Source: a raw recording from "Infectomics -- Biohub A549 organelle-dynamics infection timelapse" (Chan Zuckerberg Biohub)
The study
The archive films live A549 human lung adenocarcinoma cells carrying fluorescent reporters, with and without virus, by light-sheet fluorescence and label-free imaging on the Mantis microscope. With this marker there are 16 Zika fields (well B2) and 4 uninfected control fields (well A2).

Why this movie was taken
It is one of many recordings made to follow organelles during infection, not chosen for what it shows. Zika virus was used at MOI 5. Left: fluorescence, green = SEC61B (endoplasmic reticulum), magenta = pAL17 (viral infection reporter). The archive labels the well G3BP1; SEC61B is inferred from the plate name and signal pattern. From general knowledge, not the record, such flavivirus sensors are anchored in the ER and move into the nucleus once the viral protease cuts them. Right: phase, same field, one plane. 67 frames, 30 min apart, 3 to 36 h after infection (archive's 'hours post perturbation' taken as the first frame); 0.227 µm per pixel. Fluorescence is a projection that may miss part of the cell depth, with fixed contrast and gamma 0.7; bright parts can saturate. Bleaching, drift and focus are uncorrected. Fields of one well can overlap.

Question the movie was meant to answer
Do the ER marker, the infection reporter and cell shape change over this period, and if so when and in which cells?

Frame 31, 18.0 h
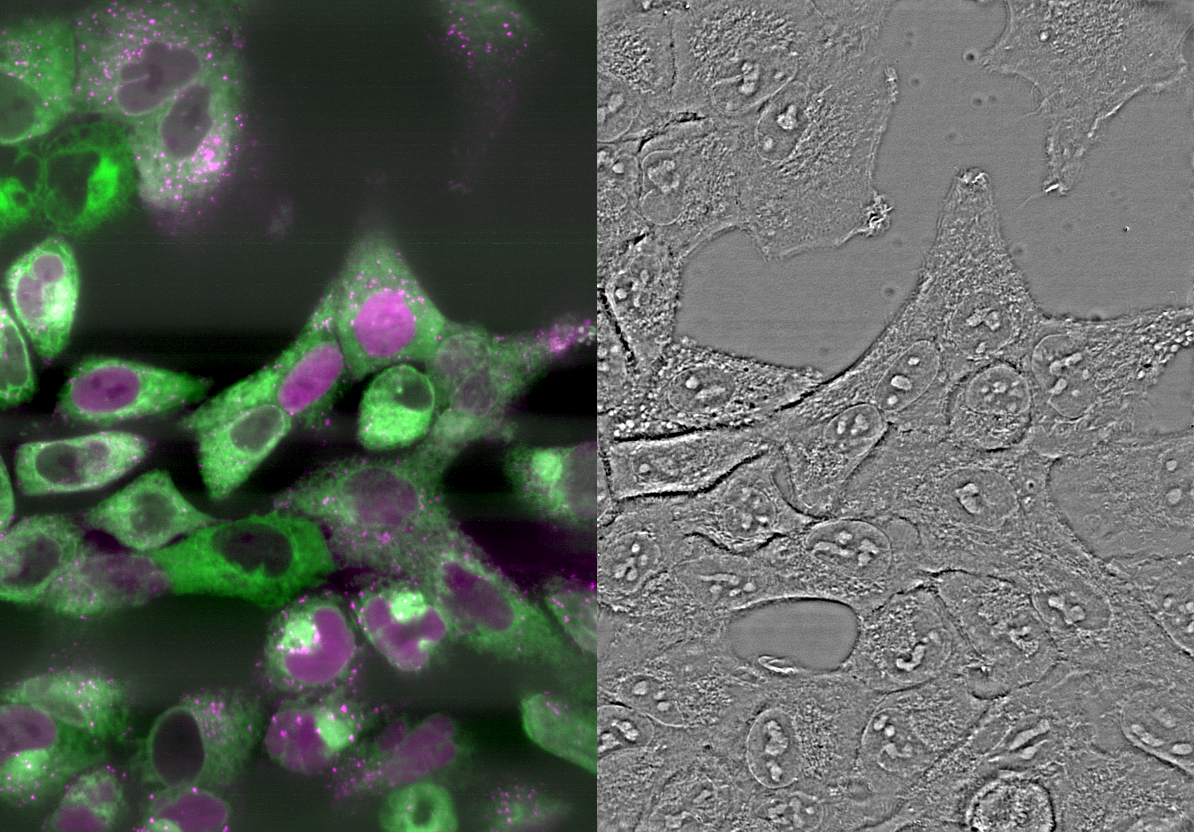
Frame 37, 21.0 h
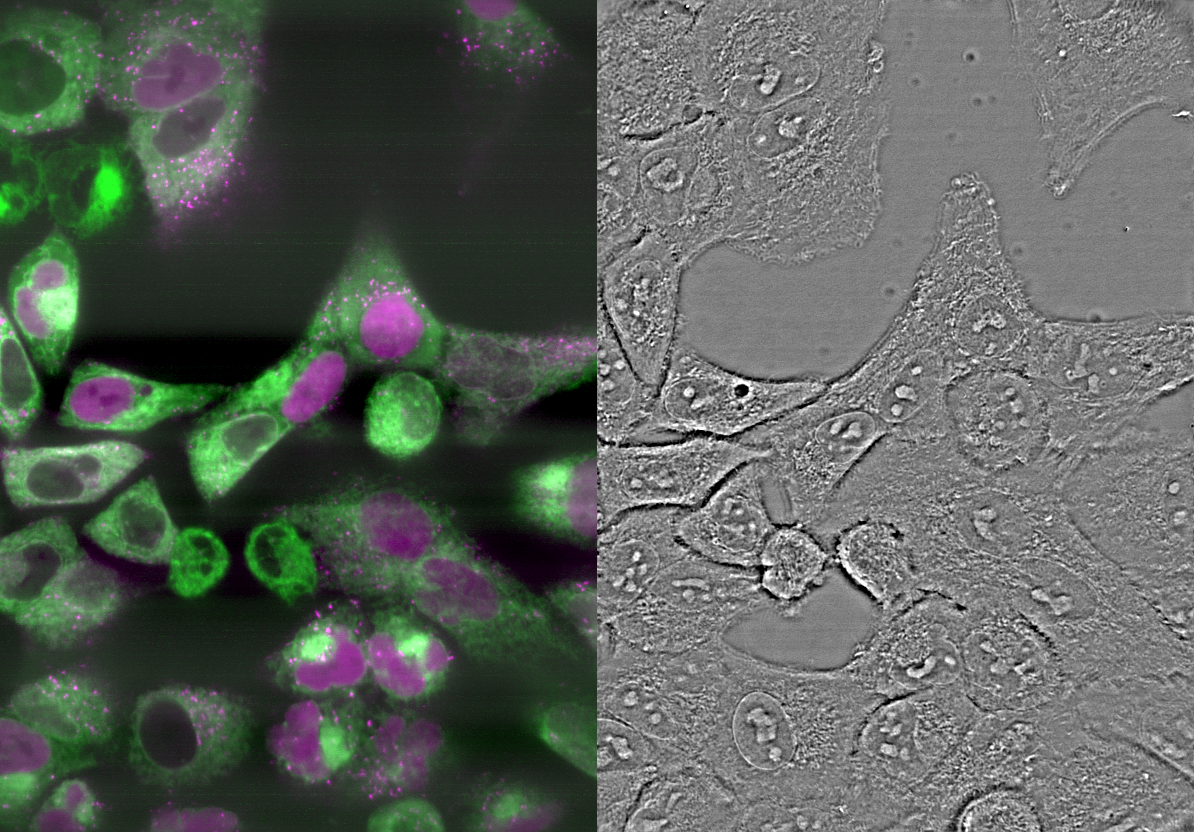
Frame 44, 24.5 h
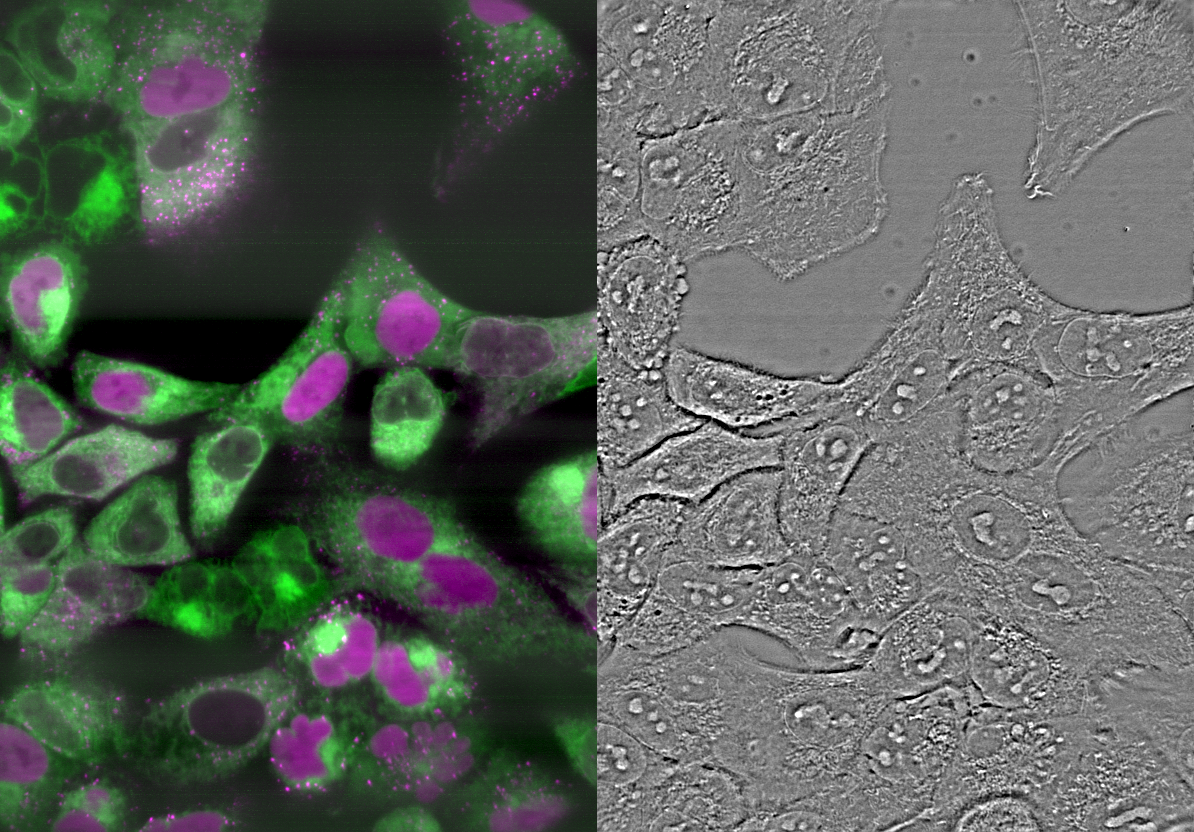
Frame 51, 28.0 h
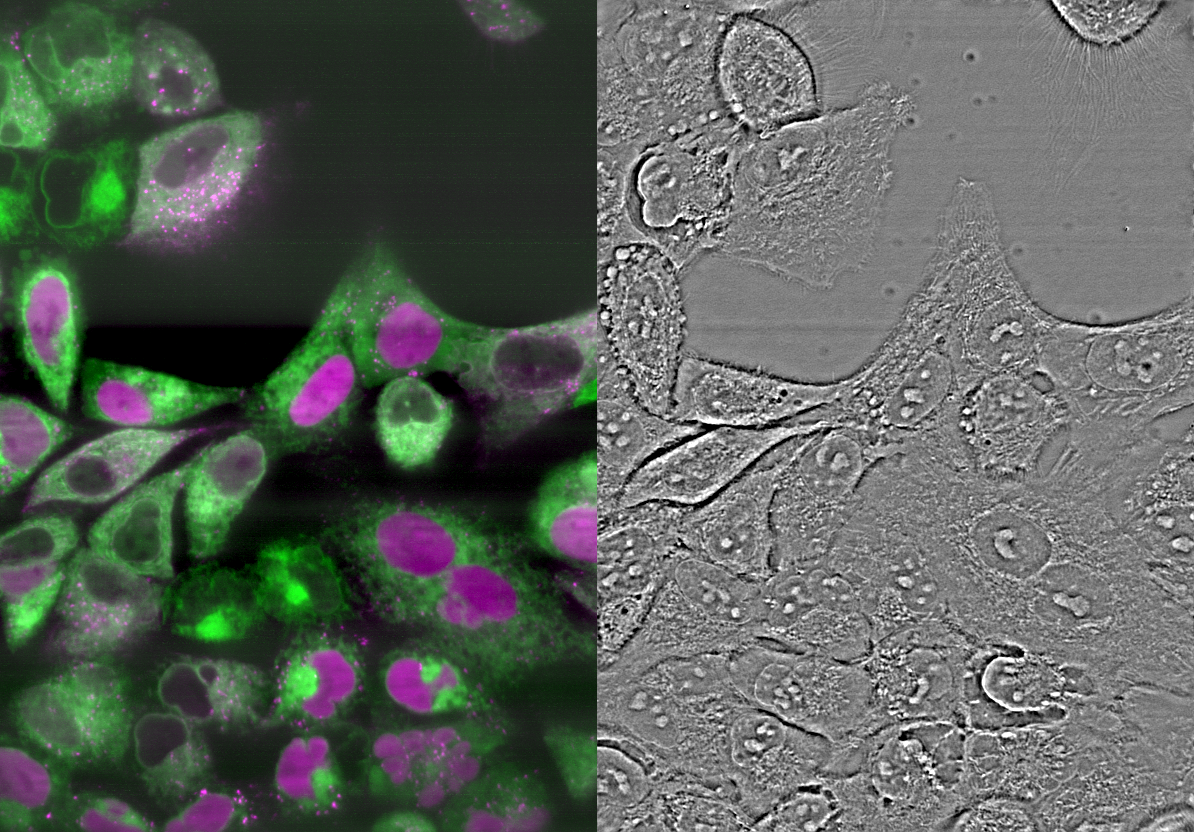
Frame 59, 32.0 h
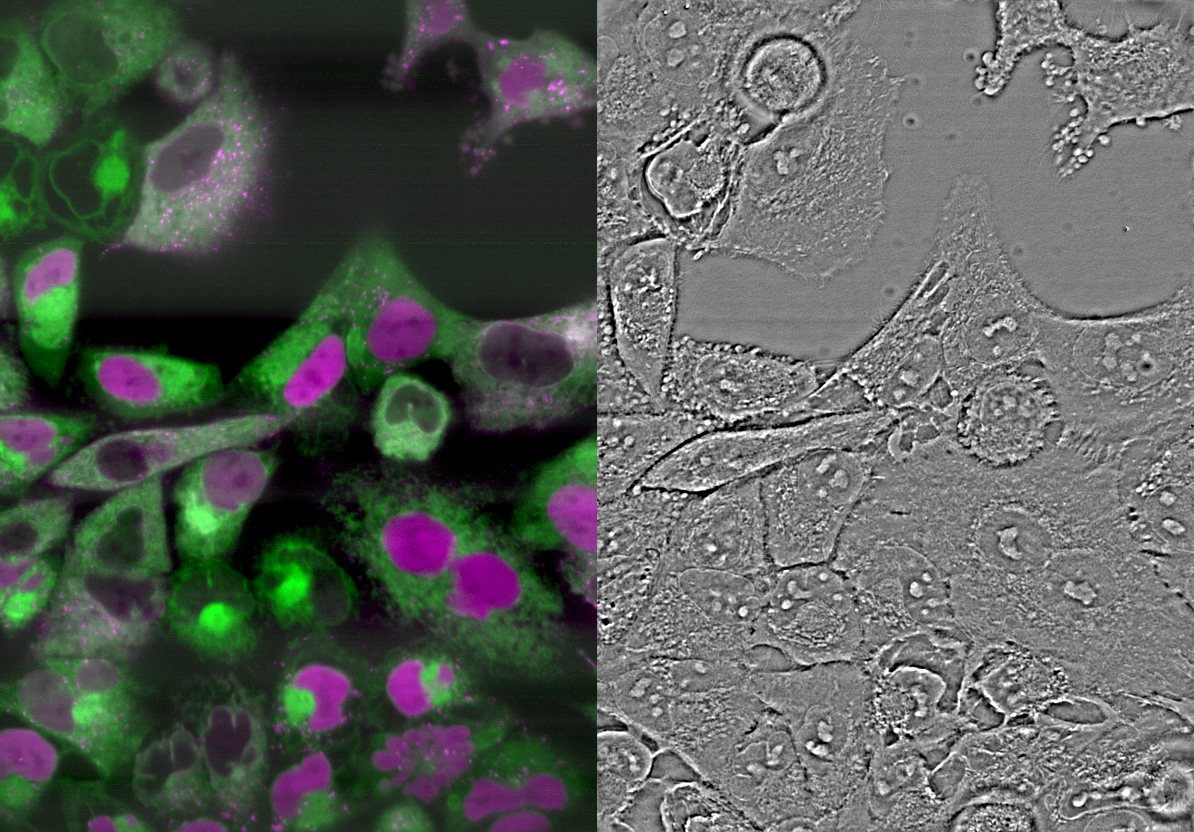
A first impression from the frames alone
Dense ER hemisphere persists for most of a day beside a dim nucleus, although the sensor is present in that ER. Seen: SEC61B packs against one side of the nucleus from about 16-18 h and stays there to about 33 h. By 30-36 h pAL17 overlaps the dense ER, yet the nucleus stays dim to the end. Its sister packed ER much later and its nucleus gained reporter. Known: viral protease at replication membranes should cut an ER-anchored sensor. Inference: the summary's 'low sensor' explanation fits this cell poorly. Either this ER mass is not viral, the protease there cannot reach the sensor, or the released fragment is not imported. Some ER masses may therefore be a non-viral state, such as crowding in a rounded cell, which would limit SEC61B packing as an infection readout.

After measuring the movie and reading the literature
Dense ER beside dim nucleus looks like uninfected cells
One cell in a Zika-infected field keeps a thick cap of endoplasmic reticulum beside a nucleus that never turns infection-positive, but ten of ten measured uninfected cells have their ER spread in the same proportions, so it is most simply a cell that was not infected, or not yet.

What cannot be tested comes first: the movie holds no stain for virus, so whether this one cell was infected is inferred.

A cell born at 9.5 h beside the reporter-positive spindle pair settles into a compact shape. Its nucleus is notched and pushed to one side, and bright SEC61B fills the other half from about 16 h to the end. Nuclear pAL17 stays at 0.07-0.14 on 12 of 12 frames, while its sister rises from 0.115 at 25 h to 0.363 at 36 h. The sensor is truly present in the ER: 8 of 8 low-sensor cells with bright ER masses cap bleed-through at 0.02-0.12 of SEC61B, against 0.32-0.59 here. The first reader was right that 'low sensor' does not fit.

Two parts of the description fail. The sister had bright one-sided ER from 13.5 h with a dim nucleus, and later condensed it. And pAL17 did not newly arrive at 30-36 h; its ratio to SEC61B rose as SEC61B faded, which also happens field-wide in controls.

The deciding comparison normalises to cell size. Dense ER covers 0.26-0.39 of the target, 0.26-0.50 of 10 of 10 control cells, but only 0.07-0.24 of 7 of 7 reporter-positive cells with masses and 0.09-0.16 of 3 of 3 low-sensor cells with masses. Control cells also share the notched nucleus and the sensor in ER and rim. At 36 h, 15 of 15 positive cells exceed the target in nuclear signal and in nucleus/ER ratio.

Measurements against: the nuclear signal is above 17 of 20 controls, the ER is brighter than in 20 of 20 controls at 36 h, un-normalised dense area overlaps infected masses, and at 25 h ER concentration (1.96) exceeds all 10 controls and nears the lowest positive cell (2.03), though background was included. The cell blebs late. Slow infection is thus possible (about 10%); protease exclusion or failed import is unlikely.

The projection could exaggerate one-sidedness in a rounded cell, and clipping flattens SEC61B near 18.5-20 h; neither would create reticular sensor or hide a filled nucleus on 12 frames. Cells were chosen by eye, so no frequency is claimed, nor anything about other cells.

The remnant, that dense perinuclear ER in one cell does not prove infection, is known: a Zika study normalises against similar regions of uninfected cells, another reports bright central ER in mock cells and 18% false positives, and an ER-anchored sensor paper describes this pattern as the uninfected state. No paper accompanies this record.

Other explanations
1. Infected, but the protease cannot reach the sensor in this ER: about 7%. For: bright ER, late blebbing, concentration near the lowest positive at 25 h. Against: ER not condensed in proportion to the cell, and ER sensor not depleted.
2. Infected, fragment cut but not imported: about 3%. Against: cut fragment should be diffuse; the signal stays reticular with a nuclear rim.
3. Early or slow infection below threshold at 36 h: about 10%. For: sister turned at about 27 h; nuclear signal above 17 of 20 controls. Against: no upward trend over 12 frames.
4. Artefact (background, bleed-through, nucleus outside the projection): under 5%. Against: bleed-through cap of 0.02-0.12 in 8 of 8 cells; sharply outlined dark nucleus with a pAL17 rim.
5. Low sensor: rejected for this cell.

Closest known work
Nearest: PMC10754076 (opened). Live ER imaging in Zika infection; ER concentrates in perinuclear replication compartments. It compares with 'perinuclear similar regions' of uninfected cells, similar in area (about 22% of the cell) but with 26.7% of cell ER, against roughly 50% when infected. Same: perinuclear ER needs a normalised comparison with uninfected cells. Differs: no protease sensor in one lineage. Left as new: only a single-cell illustration with sister and sensor readout.
PMC7708840 (opened): Zika makes a dense crescent in central ER (Sec61beta-GFP); mock cells also have bright central ER, and its classifier calls 18% of mock slices infected. Fixed U87 cells.
PMC9640912 (opened): ER-anchored NLS sensor for dengue; uninfected cells show reporter and ER marker together, and nuclear signal correlates with perinuclear ER intensity in infected cells. The target matches the uninfected state. Differs: dengue, U2OS, 20-24 h.
PMC7600424 (not opened): the same design for enterovirus.

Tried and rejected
Area above 60% of the SEC61B peak, not normalised, did not separate the target from infected masses; normalising to cell size did (hand-drawn ellipses, cells chosen by eye, some ellipses including background or cutting a cell edge; control frames 1, 30, 50 and 67, infected cells all frame 67). Nucleus/ER ratio fails in very low-sensor cells (about 1 from noise) and in 2 dim uncalled cells of B2_001002 (1.1-1.5 with nuclear signal at or below 0.10), so absolute nuclear signal was used with it. One control nucleus reads 0.285, so one threshold is imperfect. Two positive-cell discs partly missed nucleus or mass (main 0, main 1), and the spindle disc missed at frame 60. Literature searches on dataset and bystander cells gave no report of this.

